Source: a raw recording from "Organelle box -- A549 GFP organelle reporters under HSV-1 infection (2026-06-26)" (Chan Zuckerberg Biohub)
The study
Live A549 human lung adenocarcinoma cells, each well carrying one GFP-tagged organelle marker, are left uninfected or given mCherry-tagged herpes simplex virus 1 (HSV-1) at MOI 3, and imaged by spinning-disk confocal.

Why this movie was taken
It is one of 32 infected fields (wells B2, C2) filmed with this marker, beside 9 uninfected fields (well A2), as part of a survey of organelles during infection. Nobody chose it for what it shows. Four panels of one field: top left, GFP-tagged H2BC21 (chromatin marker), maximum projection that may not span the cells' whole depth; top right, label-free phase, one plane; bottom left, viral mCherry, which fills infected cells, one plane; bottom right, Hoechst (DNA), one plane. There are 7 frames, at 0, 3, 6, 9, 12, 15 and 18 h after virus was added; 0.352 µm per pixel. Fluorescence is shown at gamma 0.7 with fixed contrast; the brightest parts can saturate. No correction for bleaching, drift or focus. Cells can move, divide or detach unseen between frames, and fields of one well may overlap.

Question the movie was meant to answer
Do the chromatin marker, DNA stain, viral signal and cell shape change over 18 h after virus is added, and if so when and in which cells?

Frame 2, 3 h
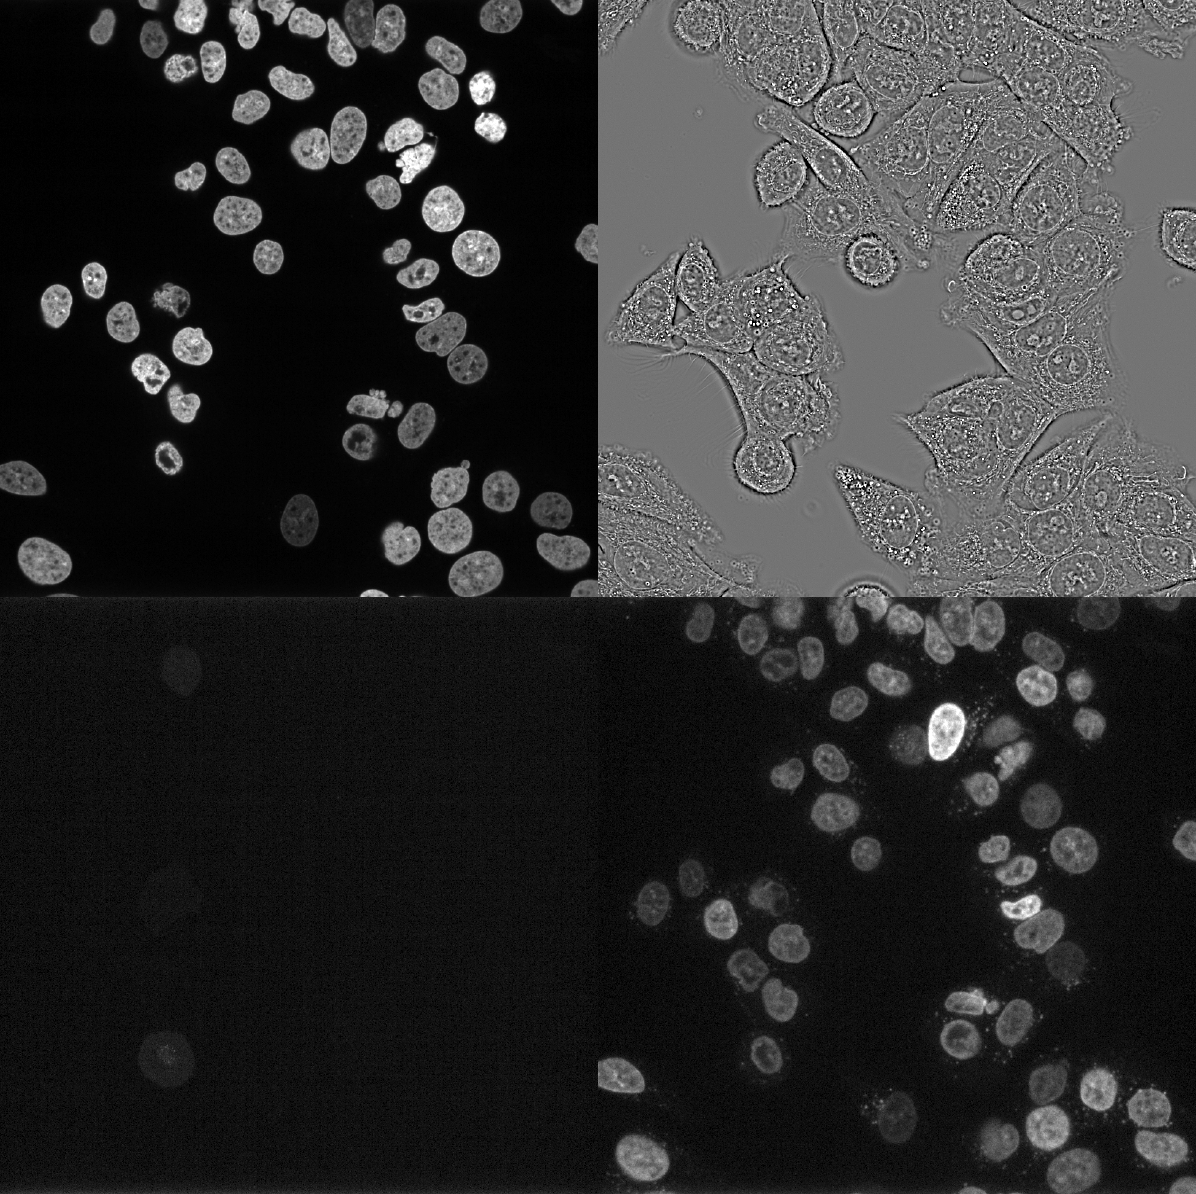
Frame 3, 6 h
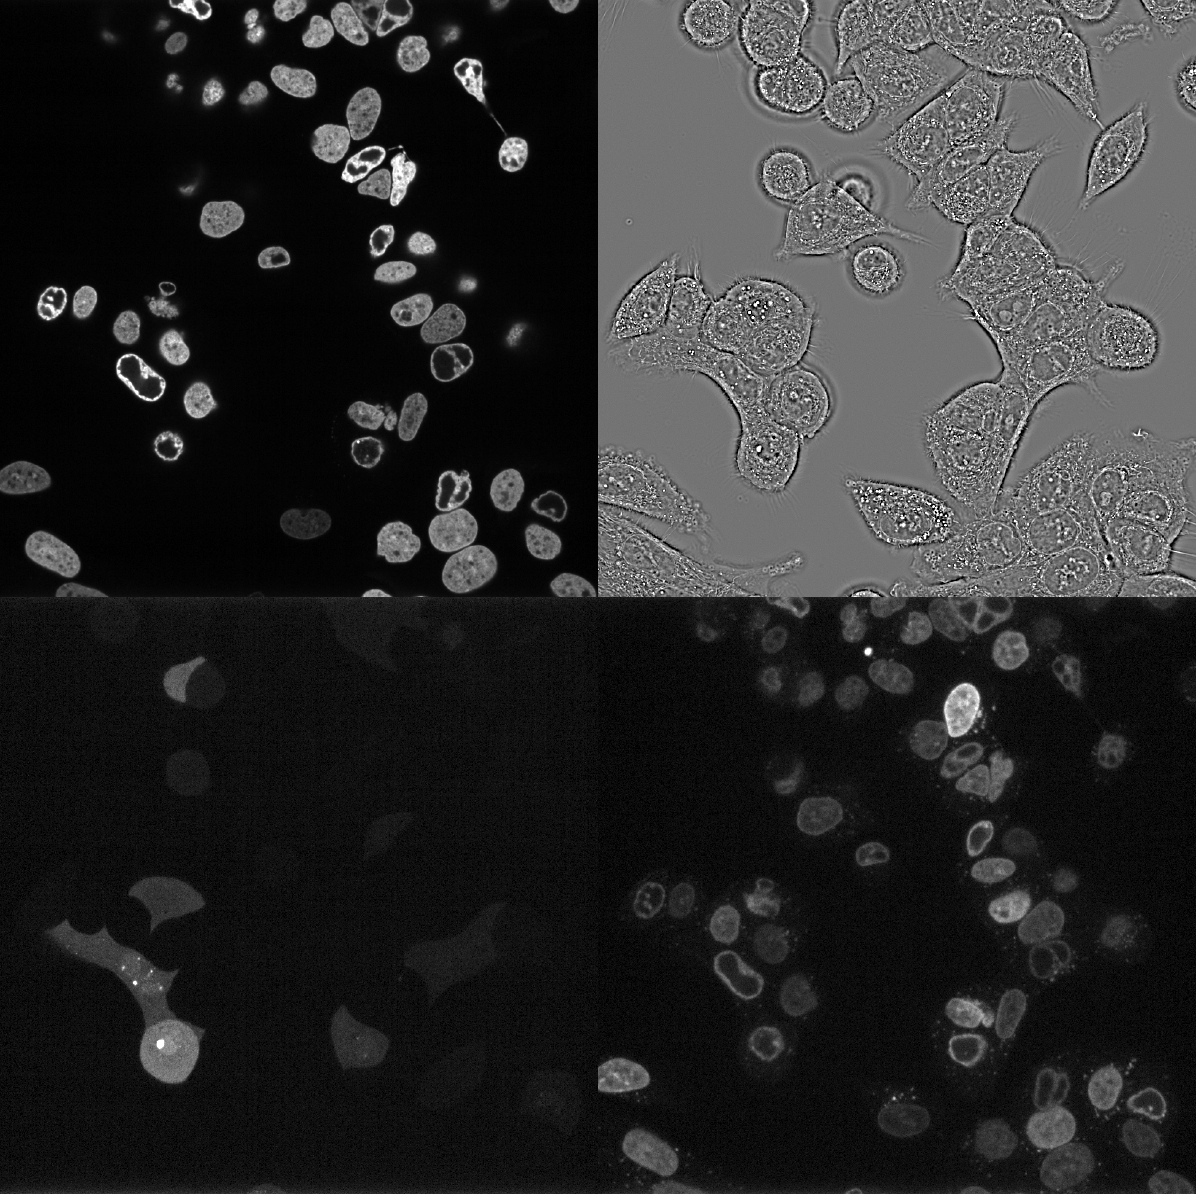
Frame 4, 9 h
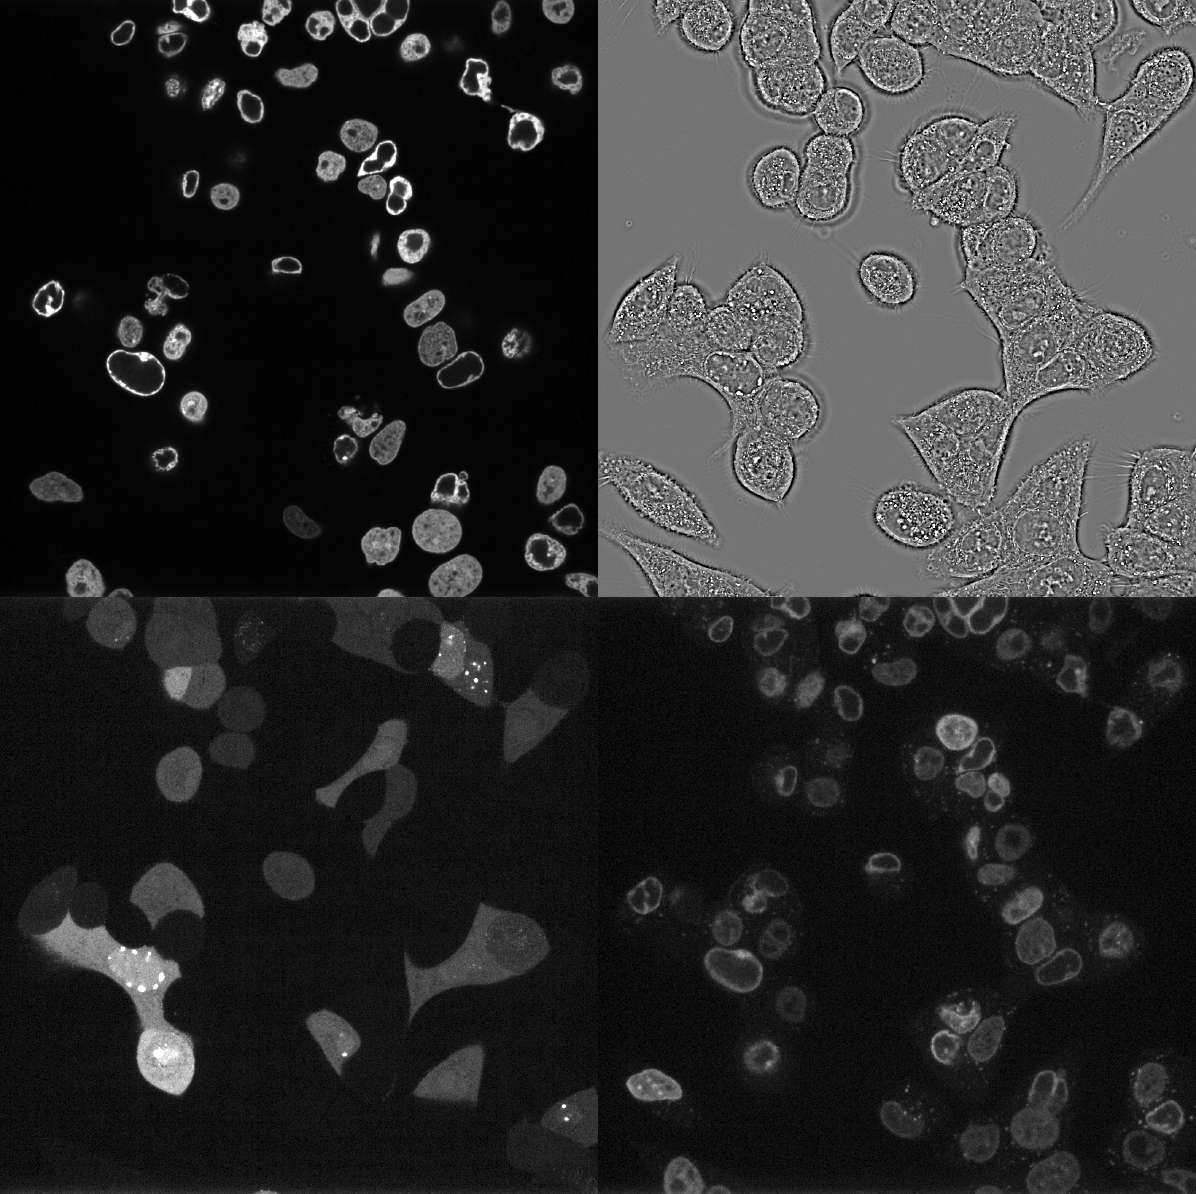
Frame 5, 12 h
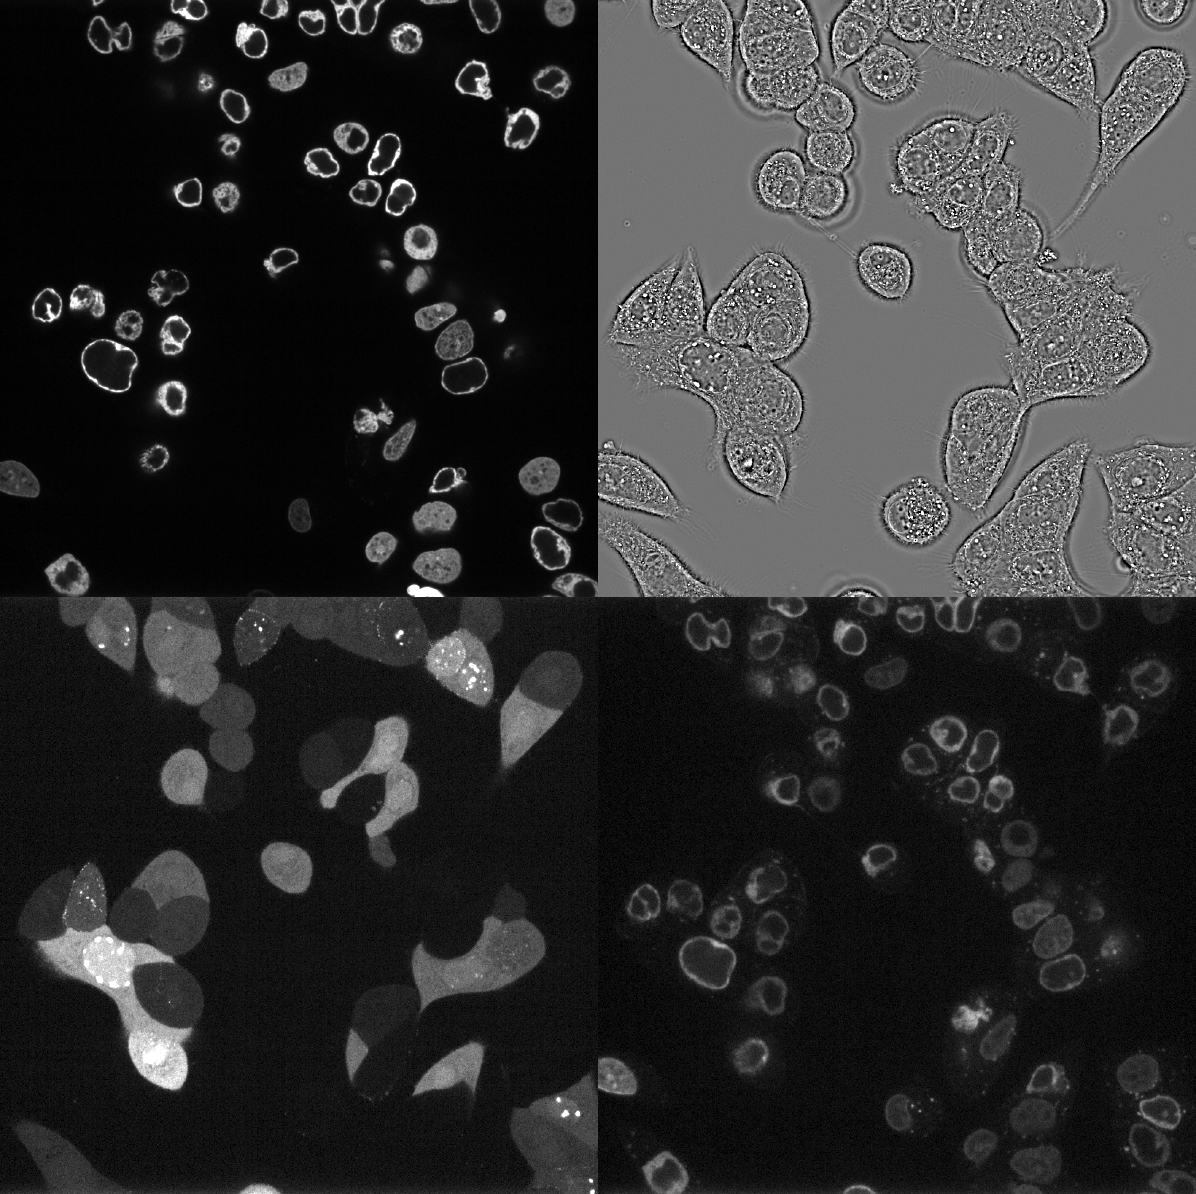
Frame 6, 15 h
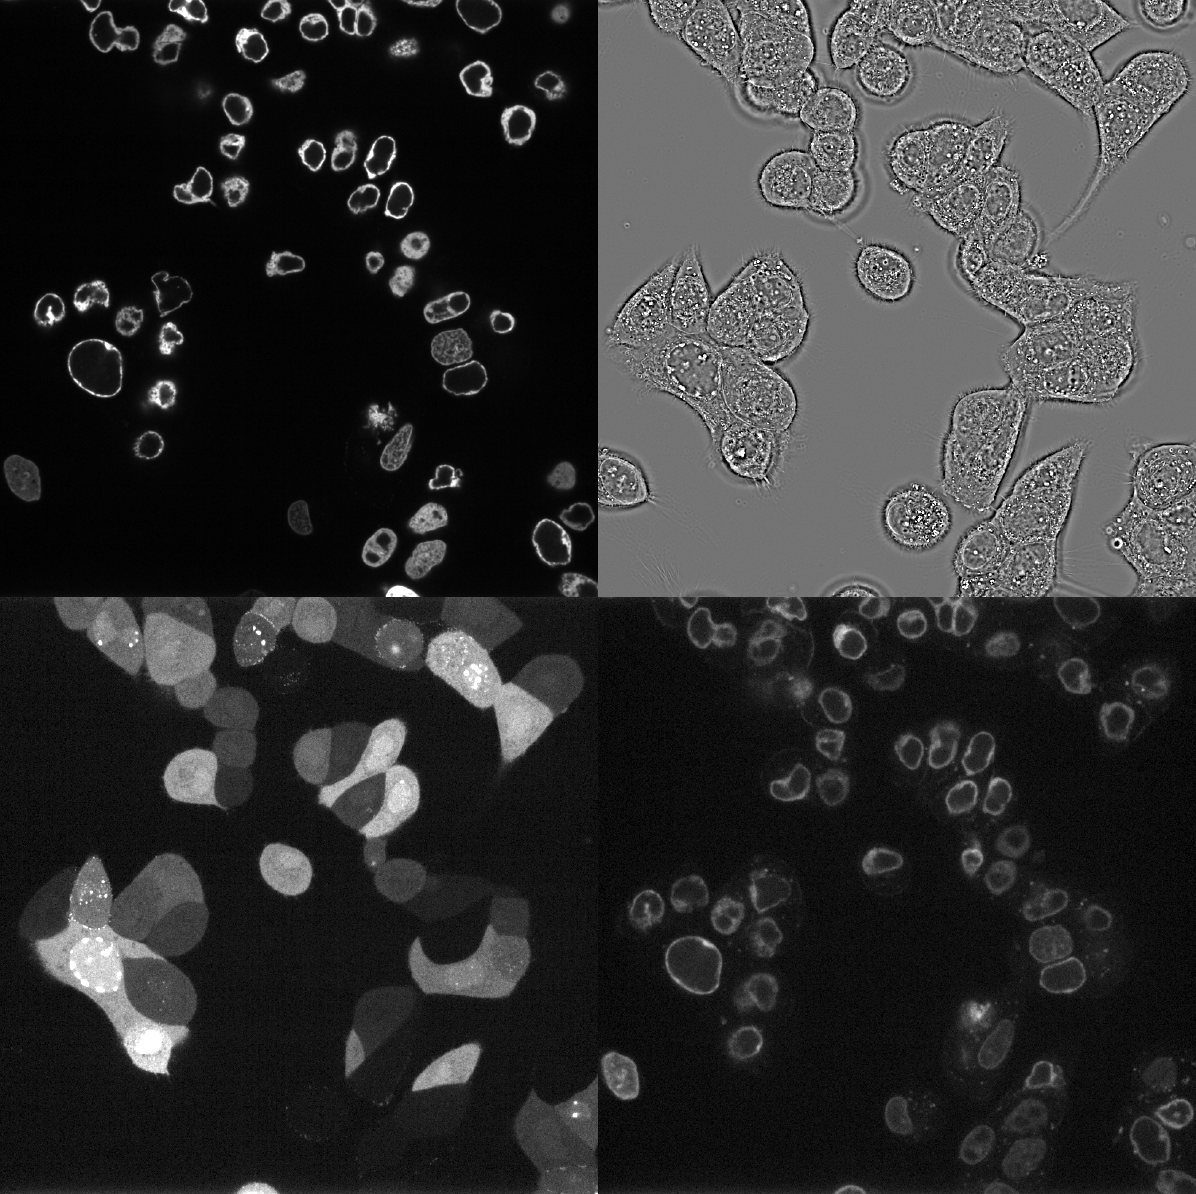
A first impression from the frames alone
One nucleus more than doubles in area and lines its edge with mCherry foci, while most infected nuclei stay compact. The notes measured this nucleus at about 140 µm² at 3 h, 200 at 6 h and over 300 by 9 h. Its H2B rim thins, and its mCherry foci go from a few at 6 h to a ring along the rim from 9 to 18 h. Most other hollow nuclei are smaller rings, and the tip cell's nucleus next to it shrank. Both cells are among the brightest for mCherry, so viral load alone does not predict nuclear size. Known: HSV-1 nuclei can enlarge as replication compartments grow, and capsids leave at the nuclear envelope. Guess: peripheral foci could be capsid or tegument assemblies held up at the envelope. Flattening, polyploidy or fusion of nuclei could also contribute to the size.

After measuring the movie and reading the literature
Infected nucleus balloons, lined with viral-signal clumps
In one herpes-infected lung cancer cell the nucleus grew in outline about 1.7-fold over 18 hours while bright clumps of the viral signal collected just inside its edge, an isolated combination of two changes already described separately for this virus.

One nucleus of one infected cell carries this finding. Its H2B-GFP turns from a filled oval into a thin shell while its outline grows, and its viral mCherry gathers in a ring of bodies just inside the shell.

The headline growth is overstated. From the 3 h trough the outline goes from 151 to 355 µm²; from 0 h it goes from 215 to 355, or 1.65-fold. The trough is shared with contracting neighbours. The nucleus was already third of 43 in area and H2B at 0 h. Growth is not a mark of infection here: 2 of 47 tracked infected nuclei grew 1.5-fold from 3 to 18 h, against 9 of 20 uninfected. What is unusual is a hollow nucleus this large: 355 µm² against a median of 131 in 81 at 18 h.

The foci are scattered at 6 h (2 of 5 near the edge) and peripheral later (11/13, 10/13, 10/13, 9/10 at 9-18 h; random placement p 0.003-0.020). They match phase-bright bodies (r 0.57-0.70) and ignore H2B gaps. Foci occur in all three other infected movies and in none of 499 uninfected nucleus-frames, but peripheral enrichment is not general (p 0.11-0.44) and the ring with ballooning was seen in no other movie opened. Two B_2_1 nuclei grew with foci but no full ring. Foci area correlates with nuclear area at 15 and 18 h, but not once divided by nuclear size. mCherry level does not predict size.

Could the projection have made it? GFP is a maximum projection of limited depth, and Hoechst and mCherry are single planes. The hollow centre implies that the top and bottom of the nucleus are missed or very thin, so part of the area change could be a shift of plane. The Hoechst plane gives the same trend (195 to 403 µm² from 3 h), which makes a projection artefact unlikely but says nothing of volume. Saturation limits focus brightness, not position. Nothing was averaged, and 3 h gaps leave the 0 to 3 h identity inferred.

Cause is untested. The likeliest reading is ordinary HSV-1 remodelling in a large nucleus, with flattening still open. Enlargement, chromatin shell and late peripheral VP5 are published (PMC6832731), as are dense nuclear aggregates of fluorescent VP26 (PMC3432071). The record does not name the mCherry fusion, so calling the bodies capsid protein is a guess. Archive z-stacks would settle volume, and VP5, UL34 and lamin staining the bodies.

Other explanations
Flattening or re-spreading without volume gain (about 30% as the main cause): the 0-3 h loss comes with contraction, and later gain could partly reverse it; no z test possible.
Ordinary growth of a large or high-DNA nucleus (about 60% as a contributor): third of 43 in area and H2B at 0 h; uninfected nuclei also grow (9 of 20). 
Projection slab or plane shift (about 10%): see full report; Hoechst plane gives the same trend.
Nuclear fusion (about 5%): bilobed outline at 3-6 h, but one starting nucleus and one continuous rim.
Capsids held up at the inner nuclear membrane (about 15%): peripheral position fits; bodies of several µm², centred mostly 1.4-2.5 µm inside, with no relation to H2B gaps, fit aggregates at least as well. Untested.
Foci in cytoplasm above or below (about 5%): at 12-18 h all lie inside the H2B edge in the plane and follow its changing outline; two of 13 at 9 h do not lie inside.
Foci drive swelling (about 5%): foci area against nuclear area 0.46 (n=37, 15 h) and 0.43 (n=44, 18 h), but size-normalised foci fraction gives 0.21 (p 0.20) and 0.25 (p 0.10), and the sign varies by field.
mCherry level drives size: no support, Spearman -0.07 to -0.28, all ns, which agrees with the reader.

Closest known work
PMC6832731 (opened by passages): nearest. HSV-1 in Vero cells: mean nuclear volume 690 µm³ uninfected, 1030 at 12 h, 960 at 16 h; chromatin displaced to the periphery (H2B in human B cells); VP5 close to the envelope increased at 16 h. Same: enlargement, chromatin shell, late peripheral viral protein. Differs: means, no ring of large bodies in one followed nucleus.
PMC3432071 (opened by passages): fluorescent VP26 forms large nuclear aggregates of amorphous electron-dense material without capsids, not replication compartments. Same: large dense intranuclear fluorescent bodies in some cells. Differs: tag known; no peripheral ring with swelling in the passages read.
PMC8673650 (passages): VP26-mCherry capsids and marginalised chromatin; single capsids.
PMC12818678 (passages): nuclear volume and height rise, nucleus softens.
PMC5473834, PMC5378911: abstracts only.
Left as new: only that both changes occur together in one nucleus, with foci becoming a peripheral ring over 6-9 h. I did not find that combination, in eight searches and partial reading.

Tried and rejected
Foci at H2B gaps: no relation. Foci peripheral in general: no, in 10, 22, 24 and 30 foci-bearing hollow nuclei at 9-18 h rim excess p 0.11-0.44. Foci-bearing nuclei larger than foci-free: p 0.18, 0.32, 0.40, 0.57 at 6-15 h; 0.04 at 18 h, uncorrected for five tests. Foci fraction against area: ns. mCherry level against area: ns. Infected nuclei as a group balloon more than uninfected: the reverse among tracked nuclei. Very large areas in C_2_11 (395-506 µm²) look like touching nuclei merged by segmentation. Phase match over all foci-bearing nuclei: ns at 9 h (p 0.28), present at 12-18 h (p 0.007 to 0.0008).

